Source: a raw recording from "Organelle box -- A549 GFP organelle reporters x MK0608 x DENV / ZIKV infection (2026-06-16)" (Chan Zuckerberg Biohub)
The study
Live human A549 lung adenocarcinoma cells carry one GFP organelle marker and one mCherry virus reporter, and are filmed in 3D on a spinning-disk confocal, uninfected or infected with dengue or Zika virus, with MK-0608 (an inhibitor of viral genome replication) or its solvent DMSO.

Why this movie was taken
It is one of 16 fields of the dengue plus DMSO (vehicle) condition, in a collection comparing infection and drug arms; it was not chosen for what it shows. Top left: GFP-SEC61B, marking endoplasmic reticulum (maximum projection, which may not span the cells' whole depth). Top right: label-free phase, one plane. Bottom left: mCherry pAL40, a dengue infection sensor; from general knowledge, not the record, such sensors are anchored in the endoplasmic reticulum and move into the nucleus once cut by the viral protease. Bottom right: merge, GFP green, mCherry magenta. Four frames, at 0, 6, 12 and 18 h after the first; filming began a few hours after virus was added (exact delay and dose not given). 0.353 µm per pixel. Fixed contrast, gamma 0.7; the brightest parts can saturate. No bleaching, drift or focus correction. Cells can move, divide or detach unseen between frames.

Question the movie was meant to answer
Do the distributions of the endoplasmic reticulum marker and the sensor, and the cells' appearance, change over 18 h, and in which cells?

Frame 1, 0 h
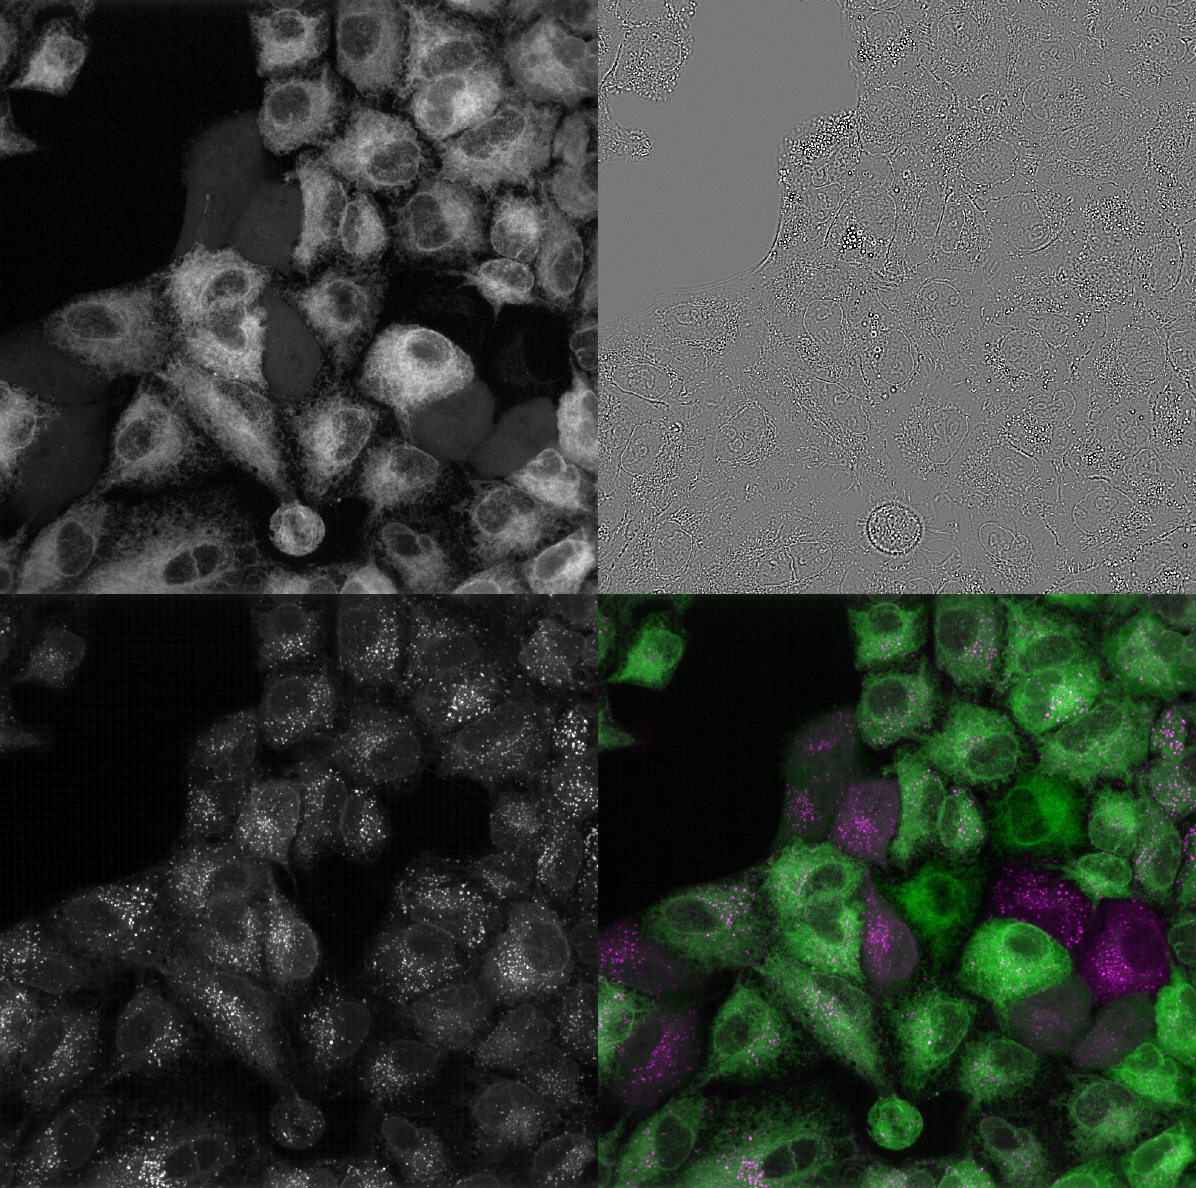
These A549 lung cancer cells provide the membrane on which dengue virus replicates. SEC61B is part of the ER channel that threads new proteins into or across the membrane. From other work, dengue's single polyprotein is inserted at the ER, cut partly by the viral protease NS2B-NS3, and the membrane is then remodelled into replication sites. Cutting should free the sensor's mCherry to enter the nucleus, so nuclear signal would report active protease. With only the vehicle DMSO present, replication is not blocked by drug.

Hours after virus addition, most cells still look like cells with an intact ER: GFP-SEC61B outlines the nuclear envelope and a network thinning toward the edges. The sensor lies mainly in cytoplasmic puncta, with a fainter haze and nuclear rim, and no nucleus is clearly filled. The puncta are probably endosomes or lysosomes, where mCherry resists degradation.

The cells express the reporters unevenly. Several carry the sensor with only dim, uniform GFP or almost none, and at least two have GFP-SEC61B without visible sensor, so those two cannot report infection. The spread layer borders a cell-free gap; one rounded cell may be in mitosis or detaching. Infection is not yet evident, which does not exclude early, low-level replication.

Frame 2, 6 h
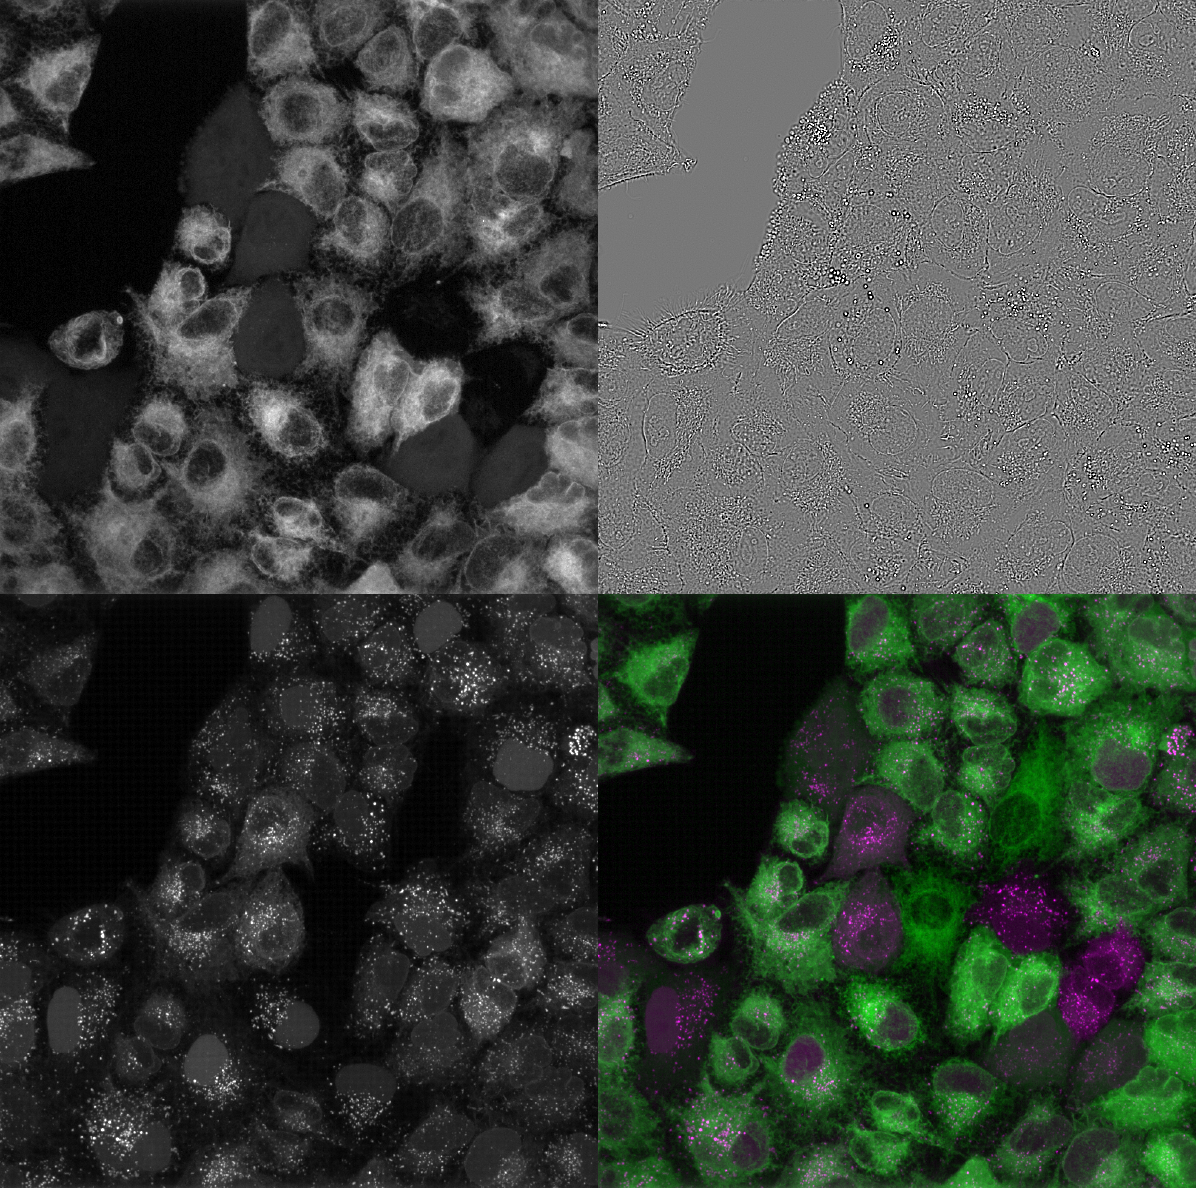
Dengue protease has probably become active in a subset of cells. Roughly ten nuclei, none of them filled at 0 h, now hold smooth, even mCherry, as expected if NS2B-NS3 has cut the sensor from the ER and released its fluorescent part. Nuclei in an uninfected field of the same experiment stay unfilled, so background cleavage is an unlikely cause. Neighbouring cells still have dark nuclei, so infection is advancing unevenly, perhaps through different viral doses or entry times. In other dengue-infected cells a similar ER-anchored reporter began entering nuclei about 8 h after infection (PMC9640912), which fits this timing. The signal reports viral protein production, not genome replication directly.

The puncta persist beside filled nuclei, which fits a lysosomal pool the protease cannot release. One filled nucleus belongs to a cell with only dim GFP, so the response does not need strong SEC61B marker expression.

The ER has not measurably changed: it remains reticular with a clear nuclear rim, and dense patches beside some nuclei occur in sensor-negative and uninfected cells too. Growth continues: a brightly GFP-labelled cell has apparently become two adjoining cells, probably daughters, and two small neighbours now sit where the rounded cell was, so it was probably in mitosis. Another cell at the gap has rounded up, from mitosis or weakening attachment.

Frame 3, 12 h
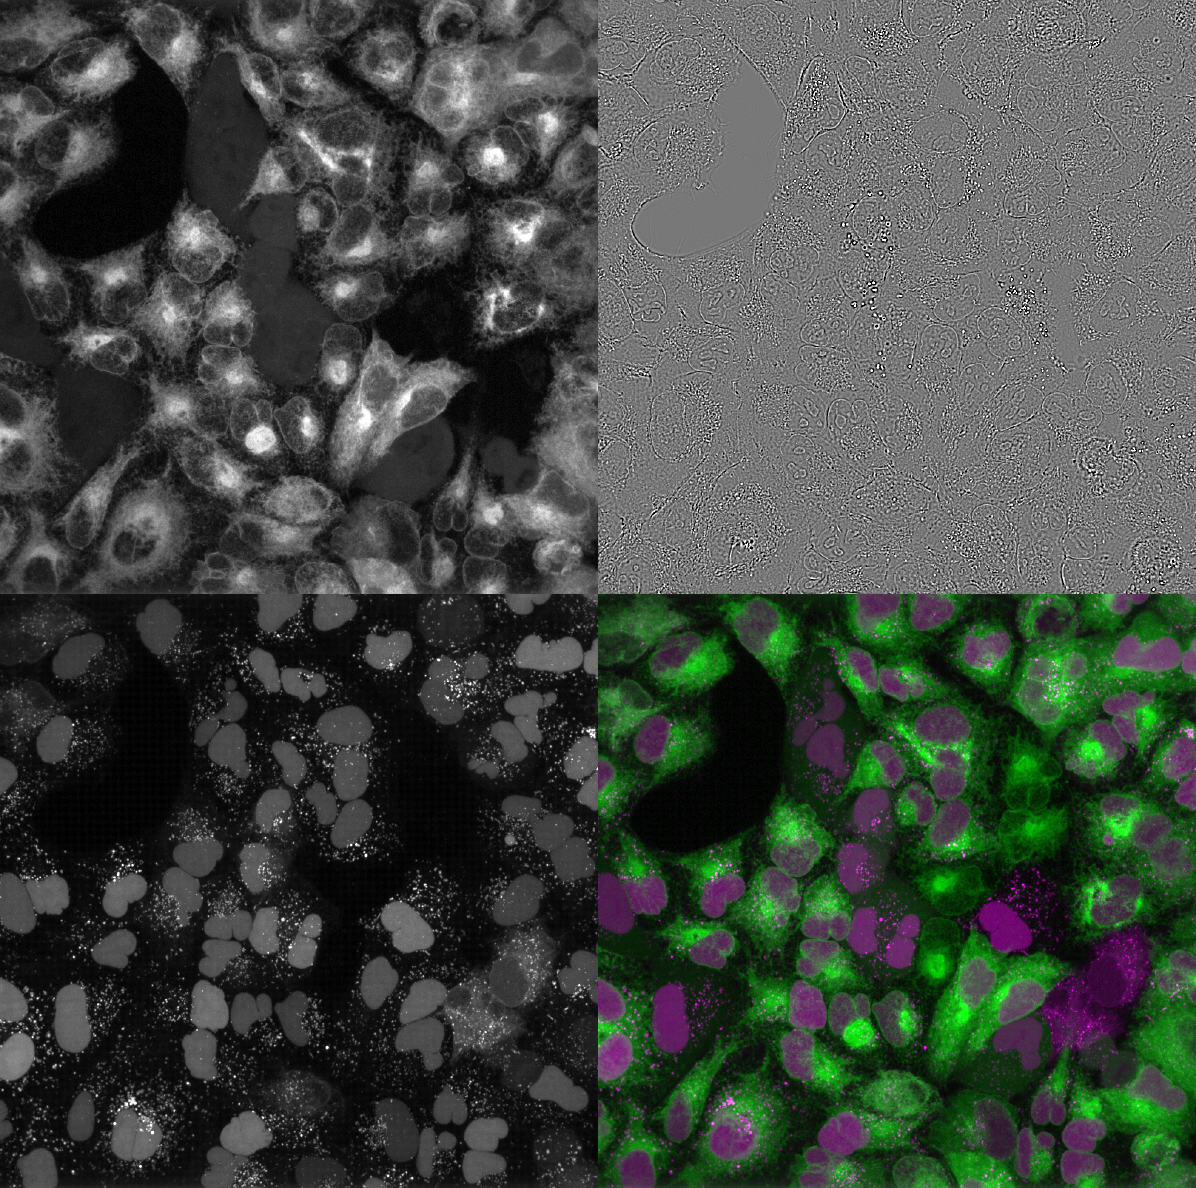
Dengue protease is now active in most sensor-carrying cells, and the ER is being reorganised with it. Smooth mCherry fills most nuclei, against roughly ten at 6 h, while the cytoplasmic haze has fallen by more than half, as expected if NS2B-NS3 moves a pre-existing ER pool into the nucleus. In an uninfected field the haze does not fall, so bleaching is not the reason. Timing still varies: two adjoining strong sensor expressors keep more mCherry in the cytoplasm than in the nucleus, so they are probably uninfected or at an earlier stage; one of them has an evenly grey nucleus that may be starting to fill.

SEC61B has gathered into dense masses or bars beside many nuclei, leaving a thinner peripheral network. Uninfected cells do not form such masses, so they belong to infection. Cells without visible sensor also form them, so sensor cleavage is not required; they are probably infected too. In Zika-infected cells similar perinuclear ER clusters hold viral double-stranded RNA (PMC10754076); whether these masses do cannot be seen here. Many nuclei are indented or lobed, often facing a mass, perhaps pushed by packed membrane or altered cytoskeleton, but some uninfected nuclei are lobed as well, so infection may explain only part of it.

The layer has spread into the gap without widespread cell loss.

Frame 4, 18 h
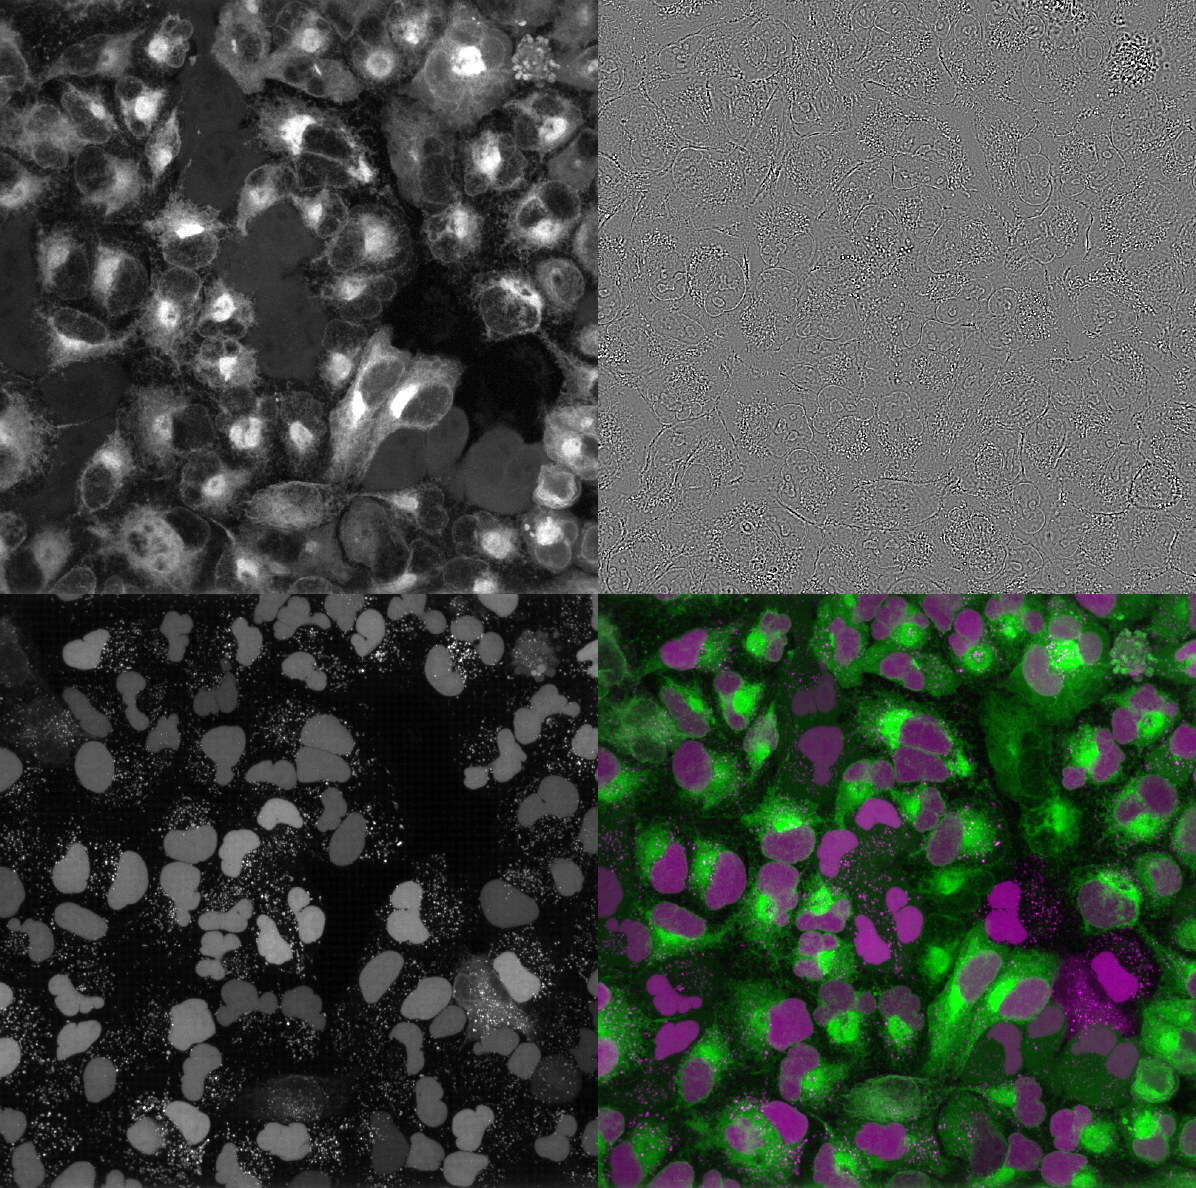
Dengue protease activity has now reached nearly every sensor-carrying cell, and ER collapse toward the nucleus has deepened. One of the two strong expressors that kept mainly cytoplasmic sensor at 12 h has converted, its nucleus now brightly filled, while its neighbour keeps cytoplasmic sensor. So at least one holdout was at an earlier stage rather than resistant.

SEC61B masses are more compact and brighter, many seated in nuclear indentations, with a sparser network outside. The large multinucleated cell, whose ER was spread at 12 h, now has a dense mass between its filled nuclei. By contrast, a few cells with hazy, uncleaved sensor keep spread, reticular ER, as do cells in uninfected fields at 18 h, which ties the masses to infection. Protease activity alone does not seem enough: in dengue fields treated with MK-0608, about twenty nuclei per field are filled by 18 h, yet most of those cells keep a spread ER. The masses therefore probably need genome replication or the larger load of viral proteins it brings. Viral membrane remodelling could pack them; in Zika-infected cells such clusters kept moving toward the nucleus during short microtubule disruption (PMC10754076), so microtubule-dependent retraction is the less likely explanation.

The gap has closed, so the cells remain motile. One cell has broken into blebs, probably apoptotic, but death is still rare.

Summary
Dengue makes its proteins at the ER, and the sensor should send mCherry into the nucleus once the viral protease cuts it. At 0 h, a few hours after virus addition, GFP-SEC61B formed a spread network and the sensor lay in puncta, haze and nuclear rims, with no filled nuclei. By 6 h about ten nuclei held smooth mCherry, probably showing protease activity in the first cells, while the ER had not measurably changed. By 12 h most sensor-carrying cells had converted and their cytoplasmic haze had fallen by more than half. SEC61B had gathered into dense masses beside many nuclei, which were often indented or lobed. By 18 h nearly all sensor-carrying cells had converted, and the masses were brighter and more compact, with a sparser network outside. Uninfected fields showed neither change. The cells divided, probably, and closed the gap by 18 h, with only one clearly blebbing cell. Infection thus reorganised the ER without rapid widespread death. The change from 6 to 12 h probably reflects mainly staggered first infections, because new virus would have to be made and then act within this time; spread to new cells is not excluded.

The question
Yes, both distributions change. The sensor moves from cytoplasm to nucleus in some cells by 6 h, most by 12 h and nearly all by 18 h. SEC61B compacts beside nuclei mainly at 12 and 18 h, in most marker-bright cells, including some without visible sensor. A few cells with uncleaved sensor keep spread ER. Cell appearance changes through nuclear lobing, gap closure and one blebbing cell; phase adds little else.

The movie answers what changes and where clearly, and other fields of the experiment help with the cause. A second dengue field with DMSO repeats both changes. In uninfected fields nuclei stay unfilled and the ER stays spread for 18 h. With MK-0608, dengue-exposed cells convert later and fewer do so, and most converted cells keep a spread ER. Cleavage thus reports infection, and the masses probably need replication or a high viral protein load. These are few fields, one well per condition. Cells cannot be tracked securely across 6 h steps, and sensor-lacking cells cannot report infection.

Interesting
1. Nuclei also become lobed in cells with only dim, uniform GFP, so lobing is unlikely to need abundant GFP-SEC61B. Some uninfected nuclei are lobed too, so how much infection adds is unsure. The masses are not made by the marker alone, since uninfected cells carry it without them, although it could still exaggerate them by sticking membranes together. Test: stain endogenous ER proteins, viral double-stranded RNA, lamin and microtubules in infected and uninfected unlabelled cells.

2. Sensor puncta look smaller and more scattered at 12 and 18 h than the bright clusters at 0 h; their mean area falls by roughly 15%. It stays almost constant in an uninfected field, which argues against bleaching, but it barely falls in a second dengue field. Cleavage may cut off their supply from the ER, or lysosomes may disperse. Unsure that infection causes it. Test: co-label LAMP1 and compare an uncleavable sensor.

3. The two late strong expressors may be daughters of one cell dividing between 0 and 6 h, yet only one had clearly converted by 18 h. Conversion time may then depend on chance entry or replication, or large sensor amounts may delay visible clearing. Lineage is uncertain. Test: image every 10 to 15 minutes and stain viral NS3 afterwards.

